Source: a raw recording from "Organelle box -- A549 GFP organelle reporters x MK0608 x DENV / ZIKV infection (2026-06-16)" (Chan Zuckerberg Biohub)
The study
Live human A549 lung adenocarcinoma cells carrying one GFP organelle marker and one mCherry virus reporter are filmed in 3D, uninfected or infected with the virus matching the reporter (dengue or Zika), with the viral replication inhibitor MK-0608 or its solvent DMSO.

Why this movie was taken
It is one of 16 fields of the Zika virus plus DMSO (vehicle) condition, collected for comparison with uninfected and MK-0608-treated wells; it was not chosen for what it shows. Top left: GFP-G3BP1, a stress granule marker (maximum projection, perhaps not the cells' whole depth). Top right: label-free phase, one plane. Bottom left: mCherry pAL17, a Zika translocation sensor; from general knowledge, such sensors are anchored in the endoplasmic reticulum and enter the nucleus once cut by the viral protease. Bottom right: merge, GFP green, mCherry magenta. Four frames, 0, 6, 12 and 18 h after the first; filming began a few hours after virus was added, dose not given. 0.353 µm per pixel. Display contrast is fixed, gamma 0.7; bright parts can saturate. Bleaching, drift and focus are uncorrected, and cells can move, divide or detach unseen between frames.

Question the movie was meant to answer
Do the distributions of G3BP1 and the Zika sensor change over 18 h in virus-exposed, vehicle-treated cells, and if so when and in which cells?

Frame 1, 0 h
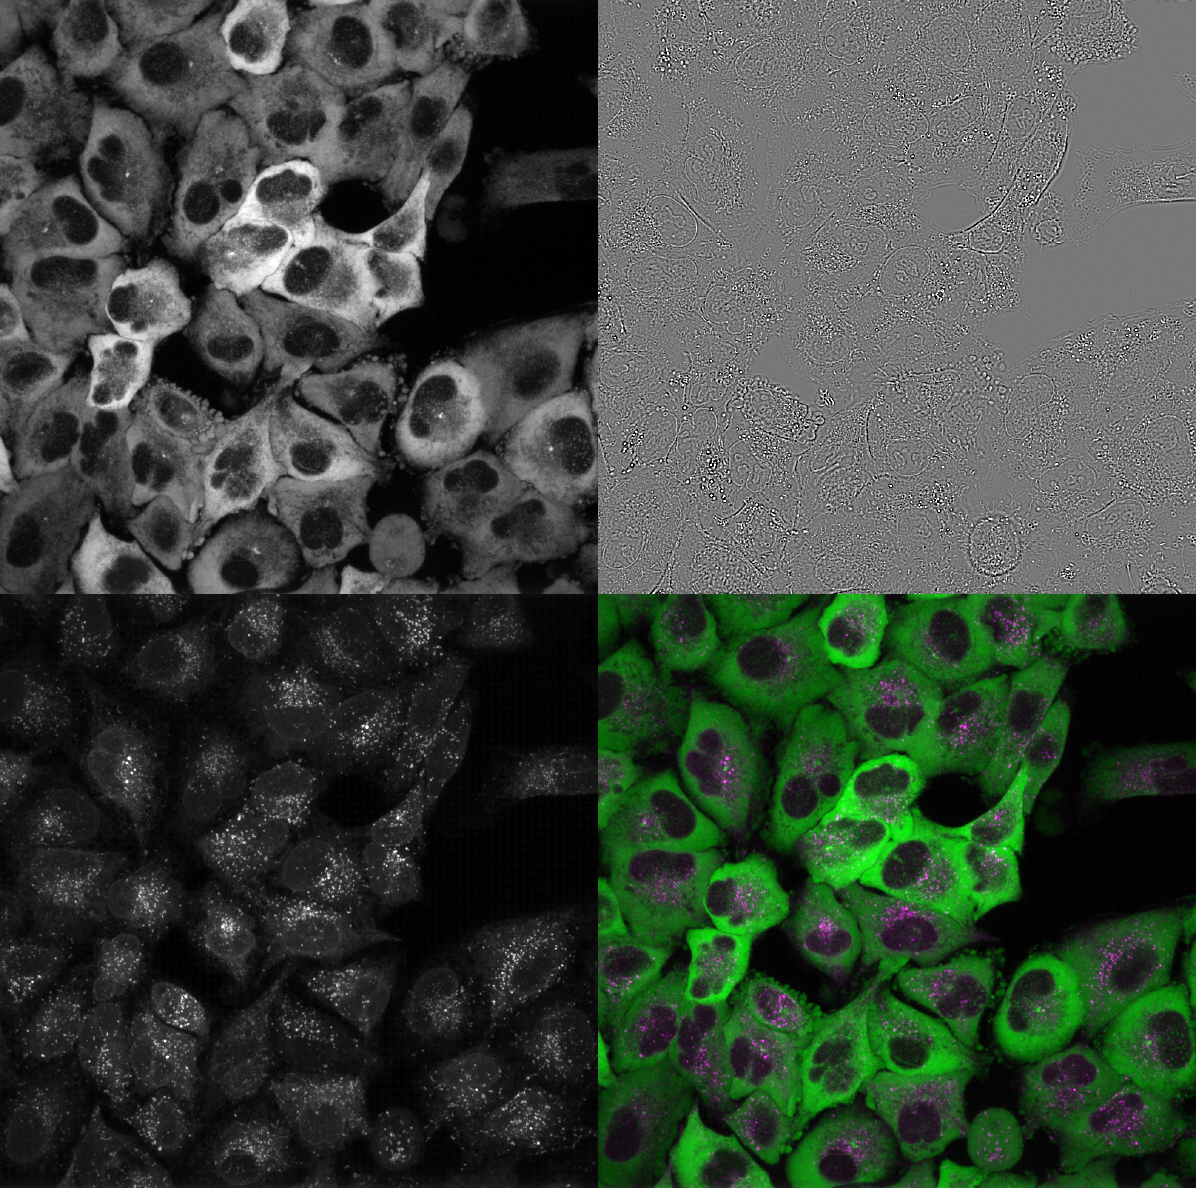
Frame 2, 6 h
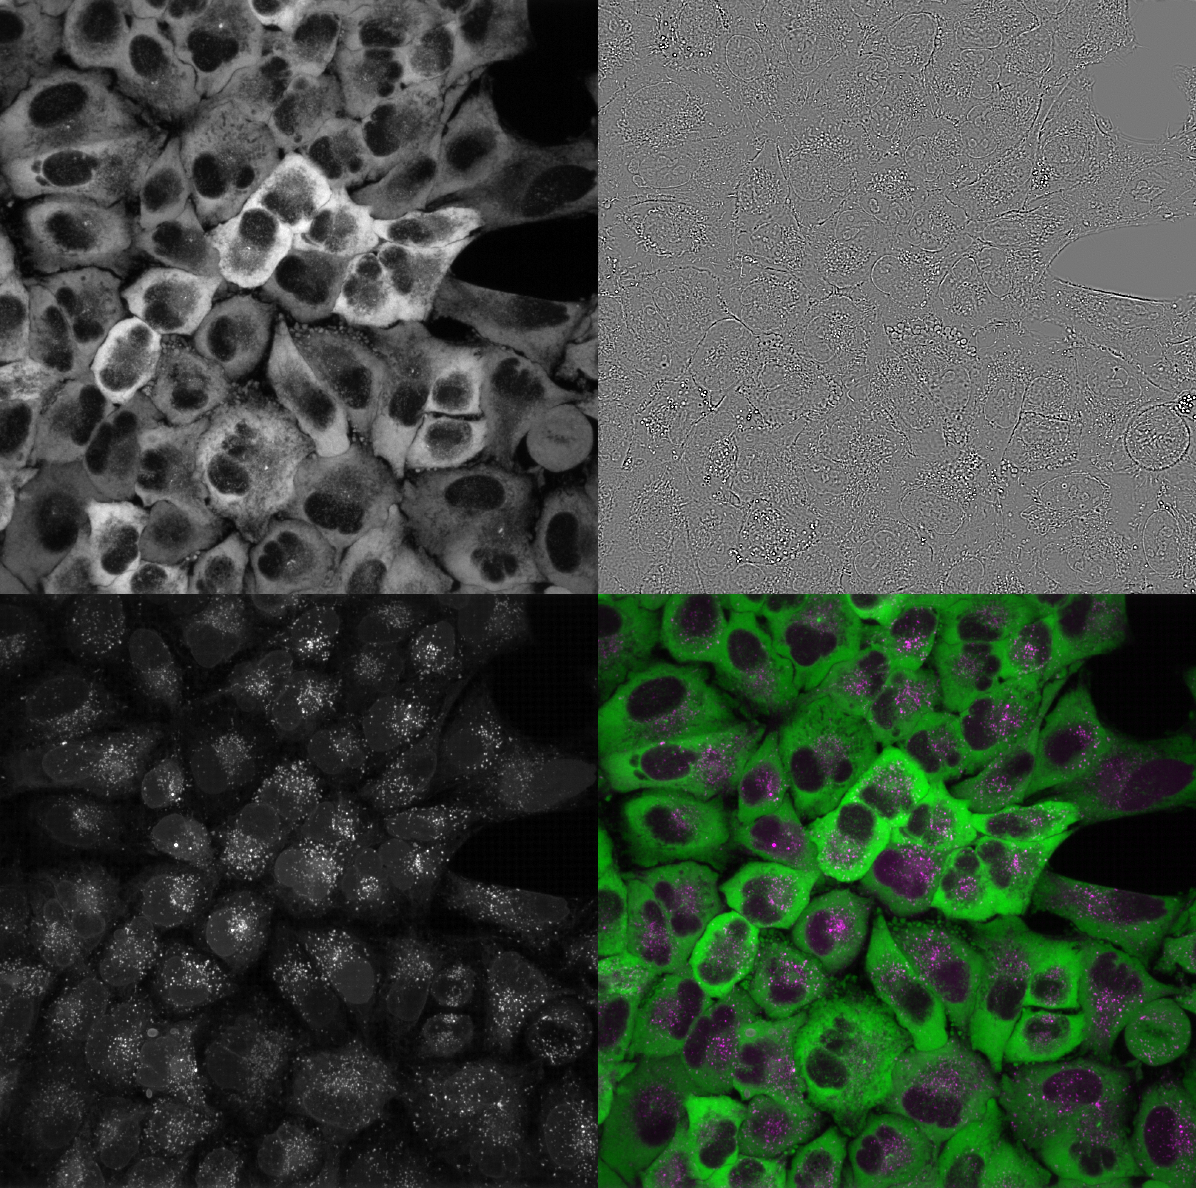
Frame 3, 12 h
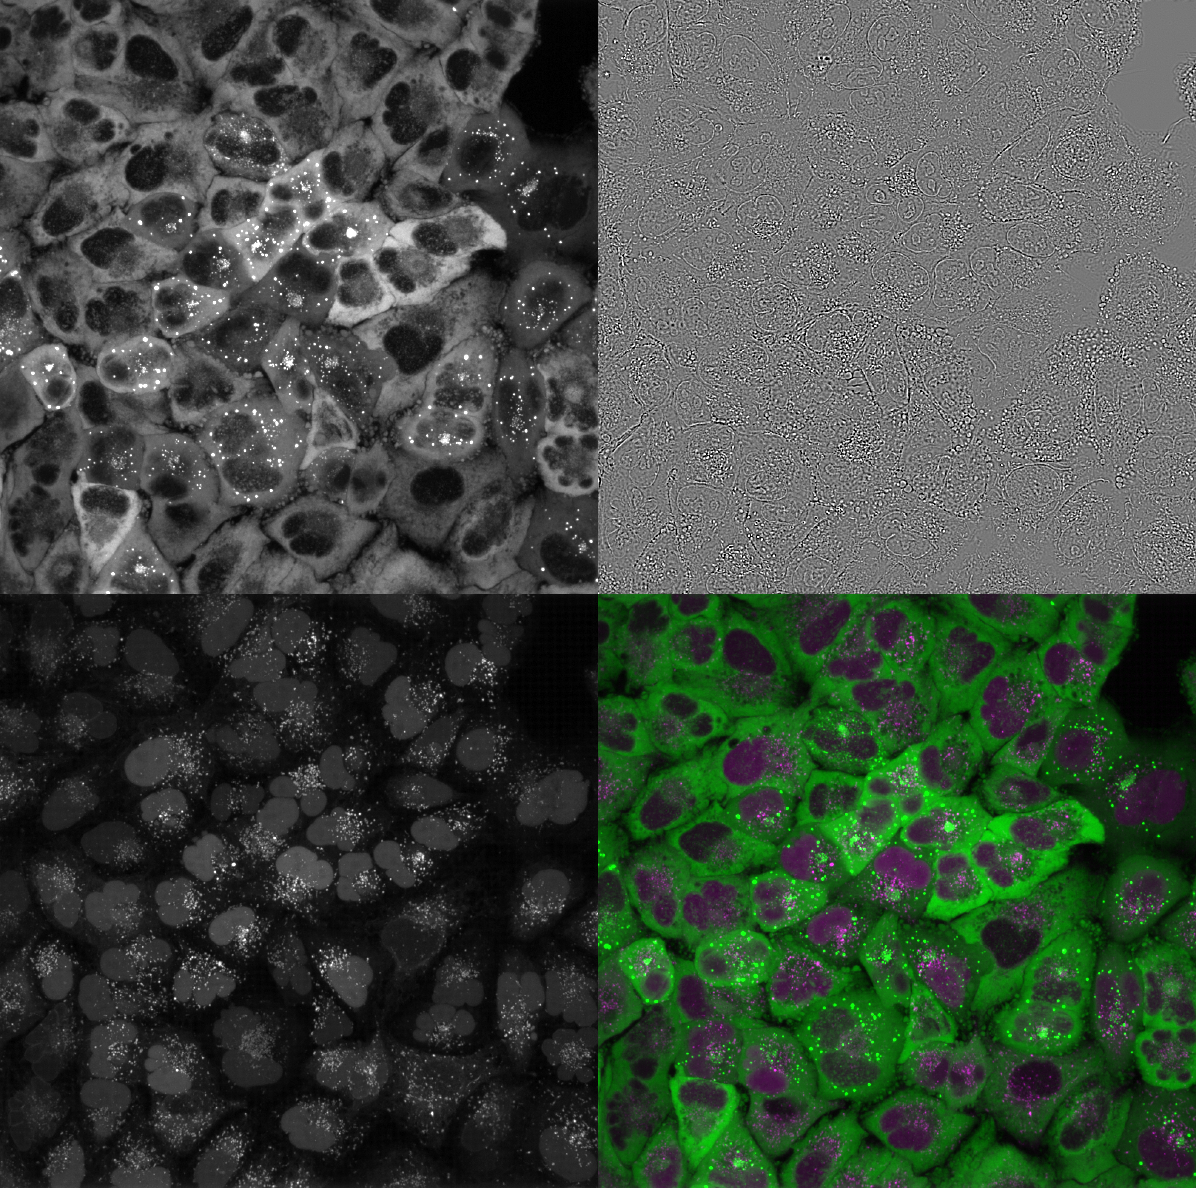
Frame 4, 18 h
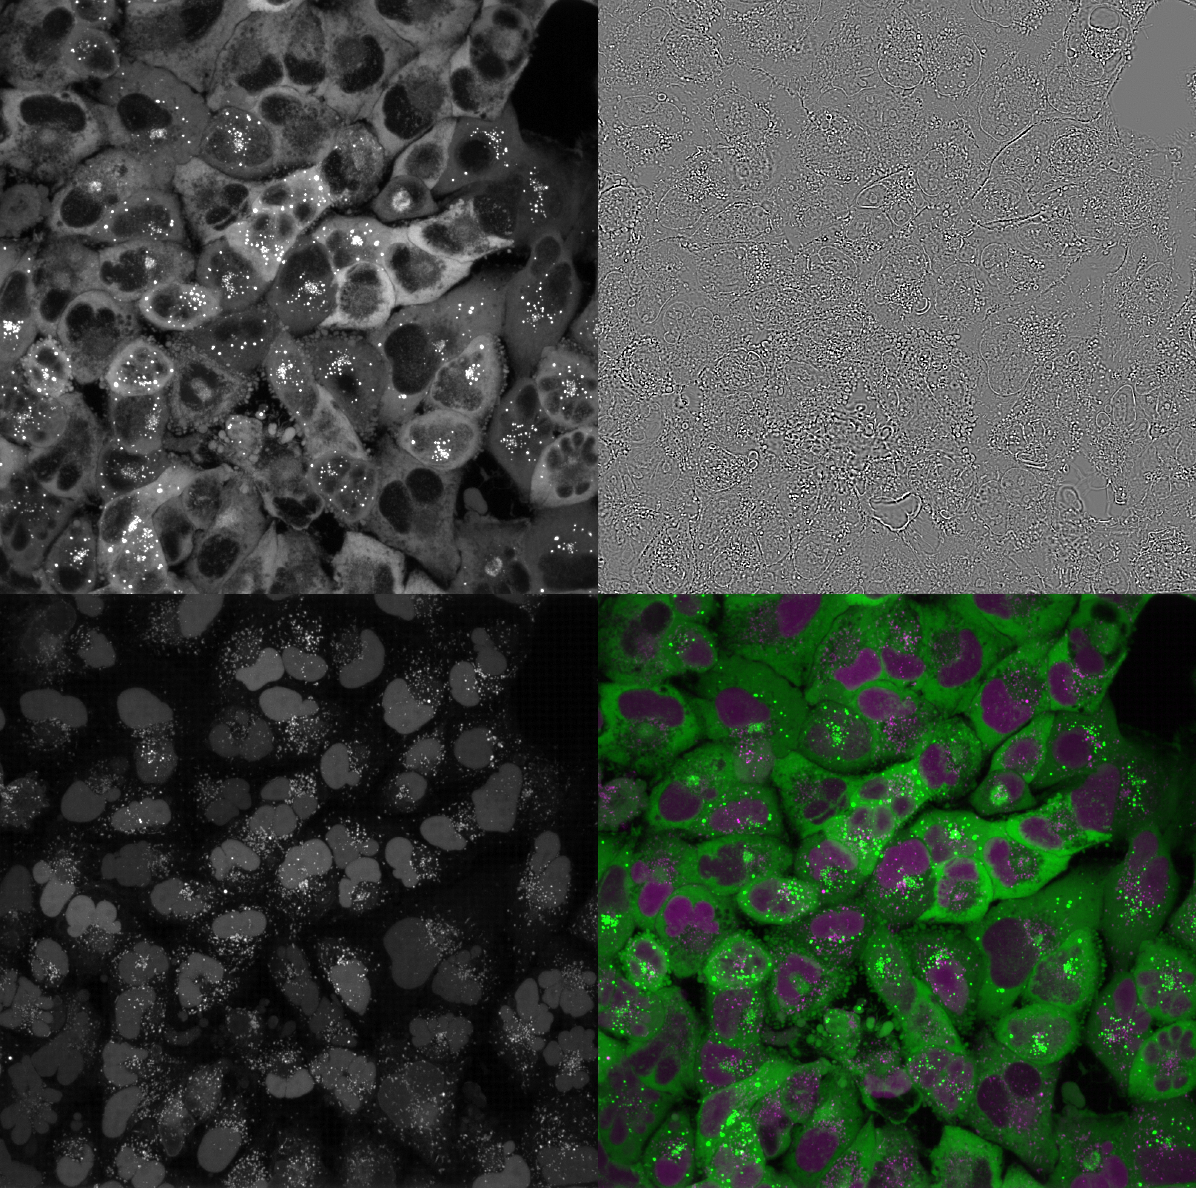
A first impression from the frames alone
Compact G3BP1 mass in the hollow of a ring or crescent nucleus. Seen: at 18 h a few cells with almost no scattered foci hold one dense G3BP1 mass encircled by G3BP1-dark nuclear area. Inference: it could be a replication-compartment or aggresome-like body pressing into the nucleus, a cytoplasmic invagination, a dying cell, or an engulfed cell fragment. The lack of ordinary foci hints at a different outcome from the common one, but confidence is low.

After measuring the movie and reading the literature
Zika-exposed cells gather G3BP1 beside the nucleus
In three fields of one Zika-exposed well, 16 compact bodies of the stress-granule protein G3BP1, about 5-9 µm across, lay beside or in the hollow of cell nuclei at 18 h; they resemble the known viral replication compartment, but no viral marker was filmed and they grade into ordinary granule clusters.

What cannot be tested comes first: no viral RNA, viral protein, ER or centrosome marker was filmed with G3BP1, and G3BP1 is a maximum projection. The nature and depth of the masses are inference. Projection could lay separate granules, or cytoplasm above or below a nucleus, into one apparent body; it does not easily explain why three control fields with the same projection and contrast show no clear one.

The masses are real. All three cells named have one at 18 h, with foci-suppressed core ratios 3.3, 2.5 and 2.6 against 1.03 in ordinary cytoplasm over lobed nuclei. The ratio includes dark nucleus, so it overstates contrast. One rule applied to every frame, sorted by eye and unblinded, gave 16 compact masses among 44 detections in three Zika+DMSO fields at 18 h, no clear mass among 17 detections at 0-6 h, and no clear mass plus one faint haze among 23 detections in all frames of three control fields. All Zika+DMSO fields share one well. Smooth raw detections before sorting differ less, 11, 10, 8 against 4, 3, 3.

Much of the first reading has to be narrowed. The nuclei are open crescents, not rings (6, 9, 6 of 12 directions). The hollow is not special to masses: nucleus occupies a median 6 directions round masses and 5 round granule clusters (p=0.11). Few scattered foci holds for 6 of 16 masses, A, B and C among them, not the other 10. Masses already occur at 12 h, and at three positions one is followed by a granule cluster at 18 h, if the cells are the same. A separate cell outcome is not supported.

The leading explanation, about 55%, is G3BP1 collected at the Zika replication compartment. That compartment is known to be toroidal or spherical, beside a bean-shaped nucleus, to cluster asymmetrically in A549 cells, and G3BP1 is known to join ZIKV dsRNA and replication complexes. The sensor was measurably nuclear in 11 of 16 mass cells and 1 of 10 control detections. Granules crowding at the organising centre remain a strong rival, about 30%, and some smooth discs may be engulfed fragments.

The record reports nothing on this and has no paper. The nearest paper opened is PMC6613768. What is left as new is a live description in A549 cells of bodies that existing work largely predicts, so the score is low. Staining for dsRNA, NS3 and γ-tubulin with 3D G3BP1, counted blind across wells, would decide it.

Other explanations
1. Stress granules or similar G3BP1 bodies crowding at the organising centre, with no viral compartment, blurred together by projection: about 30%. For: 13 granule clusters occupy the same place in the same frames; at the positions of main (295,299), C6_8 (294,204) and C6_1 (431,479), a mass at 12 h is followed by a granule cluster at 18 h, cell identity inferred. Against: masses are smoother (0.88 against 0.71, p=3e-5, but partly circular because they were sorted by eye), and some are rings. Rival and best explanation can both be true.
2. Engulfed fragment or cell within a cell: about 10% for the class. For: sharp smooth discs at C6_1 (458,210) and (223,426); at C6_8 (231,400) a mass position at 12 h shows a round body with its own bright contents at 18 h. Against: A and C are granular or ring-like.
3. Cytoplasm seen through a nuclear hollow: about 4%. Against: ratio 1.03 at ordinary lobed nuclei. Weak cases such as C6_8 (525,423) and main (505,45) may be this.
4. Dying cell: about 1% for A-C; no condensed nuclei or broken outlines. No death marker was filmed.
A distinct cell outcome is not supported: 10 of 16 masses have ordinary foci as well.

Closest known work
NEAREST: PMC6613768 (opened). Fixed Huh7 cells 24 h after ZIKV: G3BP1 changes from diffuse to colocalised with dsRNA, partly with NS5 and with E, and copurifies with replication complexes. Same: G3BP1 moves to ZIKV sites. Differs: fixed, other cell line; no compact body in a nuclear hollow in the passages read.
PMC8699624 (opened): viroplasm beside the nucleus, toroidal in 60% and spherical in 19% of infected SNB19 cells at 24 h, nucleus typically bean-like. The search for G3BP there returned no passage.
PMC13288479 (opened): WNV and ZIKV vesicles form aggresome-like clusters at the organising centre in A549 cells; G3BP1 is shown for WNV granules.
PMC13517270 (opened): ZIKV NS3 alone builds a spherical compartment-like structure.
PMC10754076 (opened): live ZIKV compartments converge beside the nucleus.
PMC10830107 (opened): stress granules in 10% of ZIKV-infected A549 cells at 24 h.
PMC11962251 (review, opened): flaviviruses recruit G3BP1 to replication sites.
PMC5533921: not in the open collection.
LEFT AS NEW: only the live A549 description, namely compact or ring-like G3BP1 bodies beside the nucleus at 12-18 h, coexisting with granules and absent in the few controls seen.

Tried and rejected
- First blob detector: marked mostly cytoplasm between nuclei and cell edges; not used.
- Second detector (ratio >1.5 at 18 h: 34, 34, 18 Zika+DMSO; 5, 4 uninfected; 4 Zika+MK-0608): mixes masses with granule clusters; replaced by a check.
- Third detector: before sorting, raw detections at 18 h are 18, 15, 11 against 4, 3, 3; restricted to smooth objects 11, 10, 8 against 4, 3, 3, a smaller contrast because smooth wedges of cytoplasm pass in every field. The difference claimed rests on unblinded sorting by eye.
- Foci-suppressed maximum at B over time (0.24, 0.36, 0.30, 0.33) did not show the onset that the eye sees.
- Core-to-nucleus sensor fraction in a check: masks failed in A, K and others (values far outside 0-1); ignored.
- A check sensor core fraction was near nuclear in A (1.04), E (0.88) and I (0.88), where puncta overlie the mass, so those do not show a position outside nucleoplasm.
- Nuclear-hollow comparison: no significant difference.

